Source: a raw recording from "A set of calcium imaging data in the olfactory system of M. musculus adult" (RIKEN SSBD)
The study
In vivo two-photon calcium imaging of the adult mouse olfactory system, from sensory neurons to mitral/tufted (M/T) cells, comparing activity during nasal airflow and during odors at several dilutions.

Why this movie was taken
It is one trial of a concentration series that includes blank, guaiacol and acetophenone trials. The mouse is tracheotomized, with artificial sniffing at one cycle per 0.6 s (inferred). GCaMP3 (brighter when calcium rises) is imaged in the olfactory bulb, in M/T cells (dendrites in glomeruli, inferred). The odor, guaiacol 1:300, is inferred from the file label. Stimulus times are not recorded; onset at about 55 s is inferred from signal timing in sampled trials of the series. Both panels show the same 493 x 24 µm strip, 0.66 µm per displayed pixel. Top: fluorescence (gray). Bottom: dF/F against the mean of 48-53 s, 4 µm blur: black no change, red +30%, yellow +80%, white +150% or more, blue -25%, cyan -50%. There are 208 frames, 0.105 s apart, each the mean of 3 scans, from 48.0 to 69.8 s of a 73 s recording. Motion and bleaching are not corrected; detector offset is not subtracted.

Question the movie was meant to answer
Does calcium in different parts of the strip change around the odor period, and if so where, when and in which direction?

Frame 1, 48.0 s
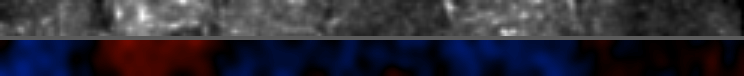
The strip crosses the glomerular layer of the olfactory bulb, where the apical tufts of mitral and tufted (M/T) cells probably supply most of the GCaMP3 signal. Dark seams and steps in brightness divide the neuropil into several patches. Two are brightest: one about 65-70 µm wide beside the end patch, and a larger one about 90 µm wide nearer the dim end, both plausible sizes for single glomeruli. From other work, each glomerulus collects axons from sensory neurons expressing one receptor type. Their glutamate excites the M/T tufts, while periglomerular and short-axon cells inhibit them, so an odor can raise calcium in some glomeruli and lower it in others. Airflow alone can also drive sensory neurons, some of which are mechanosensitive, so artificial sniffing may pace the bulb without odor. The trial asks how guaiacol, expected near 55 s, changes this ongoing activity in each glomerulus.

For now the bulb is presumably in its pre-odor state, but it is not quiet or uniform. M/T dendrites in the bright patch beside the end patch sit about 8% above their own 48-53 s mean, while most other patches, including the larger bright one, sit about 3-6% below theirs, and the dimmest end is near its mean. Because the change fills a whole patch, dendrites sharing a glomerulus are probably fluctuating together, perhaps at different phases of the sniff cycle or spontaneously. One frame cannot separate these, and small tissue movement could contribute.

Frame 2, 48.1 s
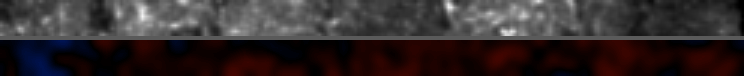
The bulb is still in its pre-odor baseline, and the patch-by-patch differences of the first frame have nearly vanished within a tenth of a second. M/T dendrites in the bright patch beside the end patch fall from about 8% to 2% above their mean, while the patches from its other neighbor to the dim end, slightly below or near their means before, now sit about 3-4% above. The end patch is still slightly low.

A tenth of a second is about one-sixth of the inferred sniff cycle, so airflow-driven input that is rising in most glomeruli while it falls in one could make their levels cross like this. Two frames cannot show a rhythm, though. GCaMP3 releases calcium with a half-time of about 0.46 s at 20 °C and dims faster than that in beating heart cells [PMC4630588], so a fall of this size is possible if tonic activity keeps the resting signal high. The bright spots stay in place to within about 0.1 µm, so sideways movement does not explain the change. These small swings set the baseline variability that a guaiacol response must exceed or outlast.

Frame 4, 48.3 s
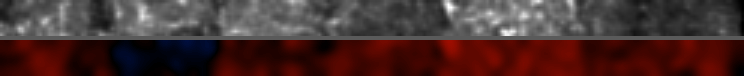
Most of the strip is now rising together, while the M/T dendrites of one glomerulus-sized patch move the other way, so the pre-odor bulb is showing regional differences. Calcium-dependent GCaMP3 signal climbs roughly 6-13% above its mean in most patches, highest in the larger bright one. The end patch that was low peaks about 0.1 s later than its second neighbor. Its immediate neighbor, the bright patch about 66 µm wide that was high at the start, now lies 2-3% below its mean for two frames, with edges that follow the dark seams.

Those edges fit glomerular compartments with separate inputs, probably driven by airflow at different sniff phases. The opposing patch argues against a simple whole-field brightness change, though a small tilt or focus shift could still affect patches differently. Its change from high to low over about 0.2-0.3 s, while the larger bright patch goes from low to high, is what half of a 0.6 s cycle would give. Guaiacol is not expected yet.

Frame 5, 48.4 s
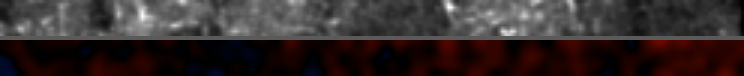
The pre-odor bulb settles back toward its mean, and the glomerular contrast of the previous frame largely disappears within about 0.1 s. M/T dendrites of the larger bright patch drop from about 13% to 4% above their mean, and the end patch and the patches in the middle drop to within 1-2% of theirs. The patch that had dipped comes back to just above its mean, so it no longer stands apart from its neighbors. The dim end stays roughly 5% up, and there a small absolute change makes a larger fraction.

This fits inputs out of phase with one another: one patch turns up as the others turn down, and their levels cross. It does not prove it, because seam-bounded edges could also arise if a slight focus shift affected neighboring compartments differently. So wide a fall is brisk for GCaMP3, but the bright spots do not move sideways, which leaves calcium, focus, or both. Less than one sniff cycle has passed, so a rhythm still has to repeat before it can be claimed.

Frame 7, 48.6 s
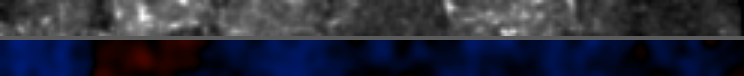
M/T dendrites in the bright patch beside the end patch separate from the rest of the bulb, still in the pre-odor period. By 48.5 s their GCaMP3 signal averages about 8% above its mean while most other patches drop 2-5% below theirs. By 48.6 s that rise has eased to about 3%, and the surrounding patches have fallen slightly further, to about 3-8% below, most clearly in the end patch.

This layout repeats that of 48.0 s, about one inferred 0.6 s sniff cycle earlier, so airflow may drive this glomerulus at a different phase from its neighbors. The patch has now gone high, low and high again while most others did the reverse, with borders that follow the dark seams, which strengthens the sniff-phase reading. One recurrence does not establish a rhythm, however. Focus shifting in step with the airflow could repeat in the same way, and lateral inhibition is an untested alternative.

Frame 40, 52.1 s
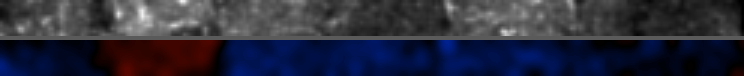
The bulb is still in its pre-odor state and now shows a steady rhythm of one cycle per 0.6 s, paced by artificial sniffing. M/T dendrites in the bright patch beside the end patch swing about 5-10% above and below their mean, and they peak nearly half a cycle (about 0.28 s) away from all the other glomeruli. Those others, including the dim end, rise and fall almost in step, within about 0.05 s. At 52.1 s the contrast matches that of 48.6 s, so several cycles have passed without a clear change in its strength or layout.

This strengthens the sniff-phase reading: airflow could excite receptor inputs at different delays, or inhibit this glomerulus while others are driven. In other work, tufted cells lock to the sniff at a common delay while mitral cells peak at widely scattered phases [PMC7378796], so a different mix of the two cell types is a third possibility. Bright spots stay in place while whole patches change, which excludes sideways movement. Focus shifts locked to airflow are not the main source either: in an acetophenone trial of this same strip the end patch loses its rhythm almost completely after odor onset, while the patch beside it continues to swing.

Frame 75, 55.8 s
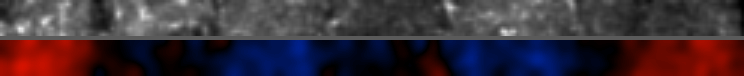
A stimulus has probably reached the receptors, because calcium in two parts of the bulb now rises well beyond the sniff-paced baseline. The ordinary rhythm persists until about 55.3 s. The end patch then climbs within roughly 0.3 s to about 37% above its mean, and the dim opposite end follows about 0.1 s later, reaching a little over 20%. By 55.8 s both have eased but remain about 15-20% up, while the larger bright patch and the patch before the middle one are back about 8% below their means.

Sensory axons are probably exciting M/T tufts in these two regions, but the two rises do not mean the same thing. In a no-odor trial of this strip the end patch surges by nearly 50% at almost the same time, so its response here cannot be assigned to guaiacol; residual odor in the line or a change in airflow could cause it. The dim end stays almost flat in that trial, which makes it the better sign of guaiacol. Bright spots in the end patch brighten in place, so sideways movement does not explain the rise. The patch beside it stays near its mean where its usual upswing is due, perhaps because lateral inhibition or altered sniff timing blunts it. The dips elsewhere look like baseline rhythm, so they do not show odor inhibition.

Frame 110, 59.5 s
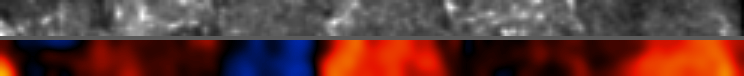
Guaiacol has probably moved the bulb into a sustained, glomerulus-specific response that builds in some glomeruli while it fades in others. The second stimulated sniff is the strongest for the end patch, which reaches about 70% at 56.1 s as the dim end reaches 72%. M/T tufts in the dim end then stay raised throughout each cycle, mostly between about 40 and 75%. The middle patch grows sniff by sniff, from about 17% at 56.0 s to above 40% at 59.0 s, without fully returning to its mean, and it peaks about 0.15 s before the dim end. Sniff-timed receptor input probably rides on calcium that GCaMP3 cannot fully clear between sniffs.

The end patch declines over the same sniffs, from peaks of about 70% to 23% with troughs near its mean; only its extreme edge stays high. It also fades in the no-odor trial, so this decline need not be guaiacol adaptation. The patch between the middle one and the bright one beside the end patch sinks below its mean and its sniff swing halves, an effect absent without odor. Lateral inhibition is plausible, although in other work strong inhibition came from only about 5% of surrounding glomeruli, spread without order [PMC6367436], and guaiacol could instead reduce this glomerulus's receptor input. The bright patch beside the end patch begins to rise late, from about 57.5 s. The sharp opposite changes at the seam between the active and depressed patches argue against uniform bleaching.

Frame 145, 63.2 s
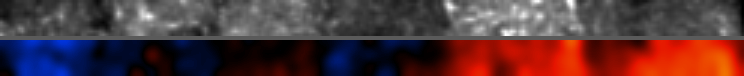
The bulb switches abruptly from its odor pattern to a different, probably post-odor pattern. Until about 61.3 s the earlier layout holds and the middle patch still grows, peaking near 55% at 60.8 s. Between about 61.4 and 62.3 s the dim end surges to 65-78% and stays there for most of a second, the end patch and middle patch collapse, the depressed neighbor recovers its full swing, and M/T tufts in the larger bright patch climb from about 15% to 34%. Sniffing is not interrupted, because the neighboring patches keep their 0.6 s rhythm. By 63.2 s the larger bright patch swings between about 15 and 35% and the dim end between about 35 and 55%. The middle patch hovers around or slightly below its mean, and the end patch lies about 6-17% below its mean all cycle.

So many glomeruli changing within one to two sniffs suggests that the stimulus ended near 61.5 s; in the no-odor trial the end patch's surge also stops then. The late rise of the larger bright patch is absent from that trial, so it is probably an odor-off response. In other work about 2% of responding glomerular regions gave such responses [PMC3578271], and M/T dendrites active after odor tend to differ from those active during it, perhaps through release from inhibition [PMC13066794]. The end patch's undershoot is also missing without odor, so inhibition after excitation is probable, with slow focus change a possible contributor. The paired collapse of the middle patch and recovery of its neighbor fits inhibition easing as its driver falls silent, but shared odor offset would do the same.

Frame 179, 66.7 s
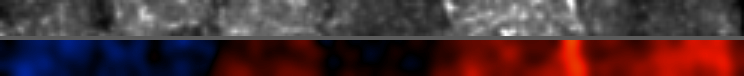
The bulb is probably recovering from guaiacol: activity is waning where it was strong, and ordinary sniff-paced swings around the mean continue elsewhere. M/T tufts in the larger bright patch now swing only about 10-20% above their mean, and the dim end reaches about 20-40%. The end patch, below its mean all cycle at 63.2 s, now climbs back to about its mean at some peaks. That partial recovery suggests fading inhibition and argues against bleaching alone.

The patch beside the end patch again peaks as the end and middle patches fall, as before odor. The dim end does not regain its old timing: it used to peak within about 0.05 s of the middle patches and now peaks 0.1-0.2 s after them, a delay that the no-odor trial lacks. Airflow-paced receptor input therefore probably persists as odor drive declines, while the glomerulus still carrying extra calcium responds later in each sniff. One thin, bright strand at the edge of the larger bright patch stays about 30-45% up, above the patch itself, and swings with each sniff by about as much as the patch does. It probably belongs to a process that holds more calcium or clears it more slowly; the strand has not moved measurably, so drift is a less likely cause.

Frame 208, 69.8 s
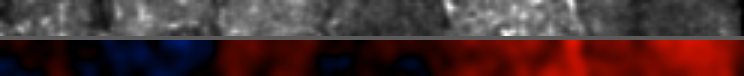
The bulb has nearly returned to its pre-odor, sniff-paced state, with guaiacol-linked calcium lingering mainly at the dim end and in the edge strand. M/T tufts in the dim end now swing only about 10-25% above their mean, and the larger bright patch falls almost to its mean at each trough. The end patch again rises slightly above its mean at peak and falls about 11% below at trough, so its earlier all-cycle depression was largely reversible, which favors fading inhibition over bleaching.

The patch beside it rises weakly as the end and middle patches fall, so the half-cycle opposition seen before odor is intact. The dim end still peaks about 0.1 s after the middle patches, so its timing has not fully recovered. Airflow-paced input therefore outlasts the odor response. The edge strand has declined to about 15-25%, as slow calcium clearance would predict.

Across the trial, calcium therefore rose in several glomeruli at different times and fell in others; one trial cannot prove that guaiacol caused each change.

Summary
In the olfactory bulb, sensory axons of one receptor type converge on a glomerulus and excite M/T tufts, while local interneurons inhibit them. From 48.0 to about 55.3 s, GCaMP3 signal swung roughly 5-10% around its mean once per 0.6 s sniff. The bright patch beside the end patch ran about half a cycle (0.28 s) out of step with all others, probably because airflow drives its inputs or inhibition at a different sniff phase.

At about 55.4 s the end patch and the dim opposite end began to rise, both reaching about 70% near 56.1 s. The dim end stayed at about 40-75% until 61.3 s, while the end patch faded. The middle patch grew sniff by sniff to 55% at 60.8 s, its neighbor was depressed with half its usual swing, and the bright patch beside the end patch rose late and weakly. Between about 61.4 and 62.3 s the pattern switched: the middle patch fell silent, its neighbor recovered, the larger bright patch rose to 35%, the dim end surged to 78%, and the end patch sank 6-17% below its mean. By 69.8 s most patches swung around their means again, with calcium still raised mainly at the dim end, in the edge strand and slightly in the larger bright patch.

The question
Yes: calcium changed by region, time and direction around the inferred odor period. It rose at both ends from 55.4 s, in the middle patch from about 56.0 s, in the bright patch beside the end patch from about 57.5 s, and most clearly in the larger bright patch at 61.4-62.0 s. It fell in the middle patch's neighbor from about 55.8 to 61.3 s and in the end patch after about 62 s.

Other trials of the same strip, one per condition, sort these changes. The dim end averaged about 55, 42 and 25% at guaiacol 1:300, 1:900 and 1:8100 and about 1% in a no-odor trial, so guaiacol very probably drives it. The neighbor's depression and the end patch's later undershoot are absent without odor; the depression appears at all three dilutions, the undershoot clearly at the two stronger. The larger bright patch's late rise appears at 1:300 and 1:900 but not in the no-odor trial. The middle patch's large rise occurs, among the guaiacol trials, only at 1:300. The end patch's early surge reaches about 48% in the no-odor trial and is missing at 1:8100, so it cannot be assigned to guaiacol. Bright spots hold their positions to about 0.1 µm, so sideways movement explains none of this. Recorded valve times and repeats are still needed.

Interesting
1. The bulb switches pattern at about 61.4-62.3 s. The dim end surges as the odor pattern collapses, with peaks only 0.4 s apart, while neighbors keep the 0.6 s rhythm, so a skipped sniff is unlikely. A surge at this time recurs in all three guaiacol trials and, at about 20%, in the no-odor trial, so it is not spontaneous. A valve-linked airflow change plus an odor-off response is my best guess. My confidence is high in the event and moderate in odor offset. Recorded valve and airflow signals, and varied odor duration, would test it; elsewhere, such latency shifts with duration identified true odor-off cells [PMC3578271].

2. The end patch goes from early excitation to depression through the sniff cycle, then largely recovers. The excitation also occurs without odor, but the depression does not. Delayed inhibition, or guaiacol lowering receptor input, could explain it. My confidence is moderate. Imaging sensory axons in this glomerulus, then blocking GABA receptors locally, would separate these.

3. One patch keeps an opposite sniff phase before, during and after odor, and in the no-odor trial, whereas the dim end slips from nearly in step to about 0.1 s late once odor arrives and stays late. My confidence is high that the rhythm is mostly calcium, because acetophenone abolishes it in the end patch while the patch beside it continues. Changing the sniff rate, stopping airflow, and imaging sensory axons with M/T tufts would distinguish receptor input from local inhibition.

